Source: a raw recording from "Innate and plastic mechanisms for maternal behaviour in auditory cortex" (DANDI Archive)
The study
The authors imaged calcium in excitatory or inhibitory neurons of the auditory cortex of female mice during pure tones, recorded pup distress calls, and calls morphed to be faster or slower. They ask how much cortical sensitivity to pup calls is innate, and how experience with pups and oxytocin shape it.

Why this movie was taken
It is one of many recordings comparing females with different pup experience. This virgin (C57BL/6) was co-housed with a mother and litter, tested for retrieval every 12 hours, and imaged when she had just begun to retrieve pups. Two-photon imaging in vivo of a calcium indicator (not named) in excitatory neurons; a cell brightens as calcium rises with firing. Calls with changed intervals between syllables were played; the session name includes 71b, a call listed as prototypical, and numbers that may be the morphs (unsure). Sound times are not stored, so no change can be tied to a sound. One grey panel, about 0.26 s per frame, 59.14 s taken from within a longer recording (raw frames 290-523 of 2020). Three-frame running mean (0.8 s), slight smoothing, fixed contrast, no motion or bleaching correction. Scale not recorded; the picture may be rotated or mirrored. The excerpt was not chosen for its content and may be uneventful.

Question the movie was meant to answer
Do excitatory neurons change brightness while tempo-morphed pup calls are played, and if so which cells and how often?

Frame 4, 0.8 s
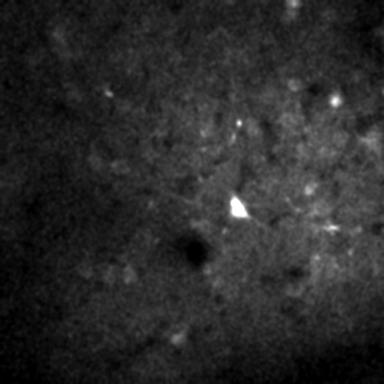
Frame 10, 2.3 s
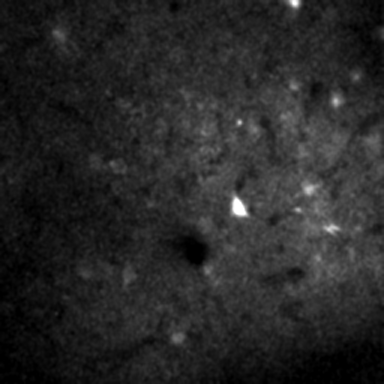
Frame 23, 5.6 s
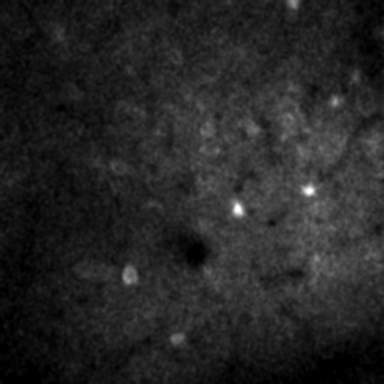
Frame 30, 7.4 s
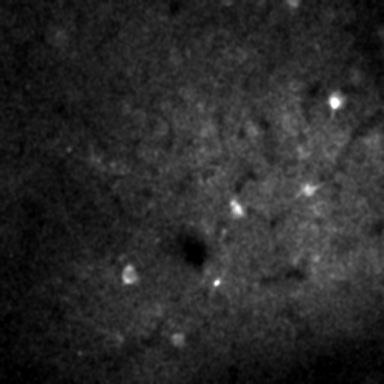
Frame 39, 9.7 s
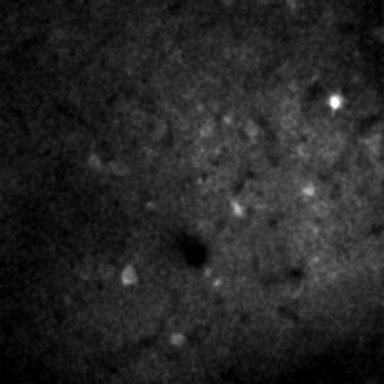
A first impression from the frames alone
The same set of separated neuronal parts lights together near 1.5 s and 45 s, and faintly near 30.5 s. Seen: at 0.8-2.3 s the triangular cell, a small spot, a neurite below and a thin upright neurite brighten together. At 45.1-46.3 s an elongated profile at the triangular-cell site lights again, with a spot, a neurite and an upright neurite in nearly the same relative places. A weak version appears at 30.2-30.5 s. The notes treat these as separate shared moments and do not link their members. Inference: either these pieces belong to one neuron whose arbor weaves through the plane, or a small fixed ensemble is re-recruited. Reactivation of one ensemble by repeats of a call would bear directly on the study. The members match by eye only, and the 30.5 s set is faint.

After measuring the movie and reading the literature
Scattered flashing bits are one winding nerve branch
Two, and probably three, separate bright bits that flash together in mouse auditory cortex are most likely pieces of one nerve-cell branch weaving through the imaging plane, while the bright triangular cell beside them flashed alongside them once and is not a repeating member.

Two tests that would settle this cannot be run: there is no depth stack to trace the branch, and no sound times to test a pup-call ensemble. All same-field data come from one mouse.

The first reader saw separated bits of neuron light together near 1.5, 30.5 and 45 s. After registration the small spot, oblique neurite and upright neurite lie at nearly the same places each time. Two episodes are clear; at 30.5 s only the spot passes a fixed threshold. Without the first episode the traces still move together (spot-oblique r=0.67, spot-upright 0.54).

The triangular cell is not a repeating member. It rises before the spot in episode 1 and is silent in episode 3. What returns there is a thin profile. Part of the bright patch below in episode 1 is another neurite.

Two other recordings show the same field. Across the three, 6 of 6 oblique events come with a spot event, 0.59 expected by shift, although 4 of 10 spot events lack an above-threshold oblique. Light bridges the spot and oblique in the three later events of one recording, above 99% of offset lines; it does not in the main movie at 45 s. The upright is bridged in two events and not in three others checked outside episode 1 and f43. So spot and oblique are most likely one neurite crossing the plane, with the upright probably part of it. That depth hides the bridge here is inference.

The profile joins 3 of 10 spot events and fires without the spot in 4 of 7, so it is probably another cell. A blob near (229,230) follows the spot in all three recordings; I do not assign it.

A hook-shaped soma about 220 px away also tends to fire with the neurite: minimum correlation 0.48 against a shuffled maximum of 0.36, 4 of 6 hook events. It was picked after the fact, is silent in episode 1, and three other small sites also pass. Its cause is untested.

Processing: the 0.8 s running mean smears onsets and strengthens apparent synchrony, so sub-second order is weak; circular shifts keep that smoothing, and it cannot put light at fixed separate places or draw a bridge. Optical sectioning is what makes one branch look like separate bits. The clips are short excerpts, so event counts are small.

The paper could not be opened. PMC12121936 states that one neurite can appear as distant regions needing grouping; PMC6974354 shows correlated branches in V1. What is left is an ordinary new example, and a warning not to count the pieces as several responsive cells.

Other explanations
Whole set is one neuron including the triangular cell (about 8%): triangle timing and silence and the profile dissociations speak against it; a depth change or branch-local events could rescue it. Needs a z-stack; cannot be run.

Separate cells re-recruited as an ensemble (about 8% for spot plus oblique, about 20% for upright, about 40% for the profile joining). Needs sound times; cannot be run. Seen for it: the hook-shaped soma and the pieces often rise together. Against: the visible bridge and 6 of 6 oblique events.

Chance linkage of the profile (about 25%): 3 of 10 spot events against 0.82 expected is few, but in the main movie shift p=0.005. Other ROIs rose at the 44th, 98th and 90th percentile at the three episodes, so episodes 2 and 3 are partly busy moments.

Axial motion or return to one depth (about 4%): no registration step, compact soma level, calcium-like decay; small z movement cannot be excluded without a second plane.

Shared neuropil (about 1%): ring-subtracted or high-passed traces; median correlation near 0 at 30-60 px. Some unrelated-looking pairs at 30-60 px also reach r 0.75 or more (0.3-2.6%), so correlation alone is not proof.

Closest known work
Nearest: PMC12121936 (opened): one axon or dendrite can enter and leave the field and appear as disconnected, far-apart ROIs that should be grouped by high correlation. Same phenomenon; tested there on hippocampal axons. Left as new: only this example in auditory cortex.

PMC6974354 (opened): apical tuft branches of single V1 layer 5 neurons show highly correlated calcium transients. Same principle; differs in area and in having identified cells and reconstruction.

PMC12685297 (opened): repeats of the same sound recruit differing ensembles in auditory cortex; bears on the ensemble rival, with cells and known sound times.

PMC8387235 (opened): related maternal-behaviour paper, photometry and tetrodes in auditory cortex; no neurite data in the passages read.

PMC10192216 (search only): somata and apical dendrites in visual cortex.

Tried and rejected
Periodicity of population rises by epoch folding, 8-60 frames: no period shared by the three recordings.
Triangular soma as repeating member: rejected.
Bead (240,122) and tail (351,252), co-lit in episode 1: do not follow the spot later.
Blob (227,231) as part of the profile's cell: withdrawn, r with profile 0.61, 0.41, 0.17 but it follows the spot in all three recordings.
Mirrored or rotated match of the NV84 field: none.
Source paper: could not be opened.
Not runnable: z-stack or sparse label, sound alignment, raw unaveraged frames, remaining frames of the recordings.

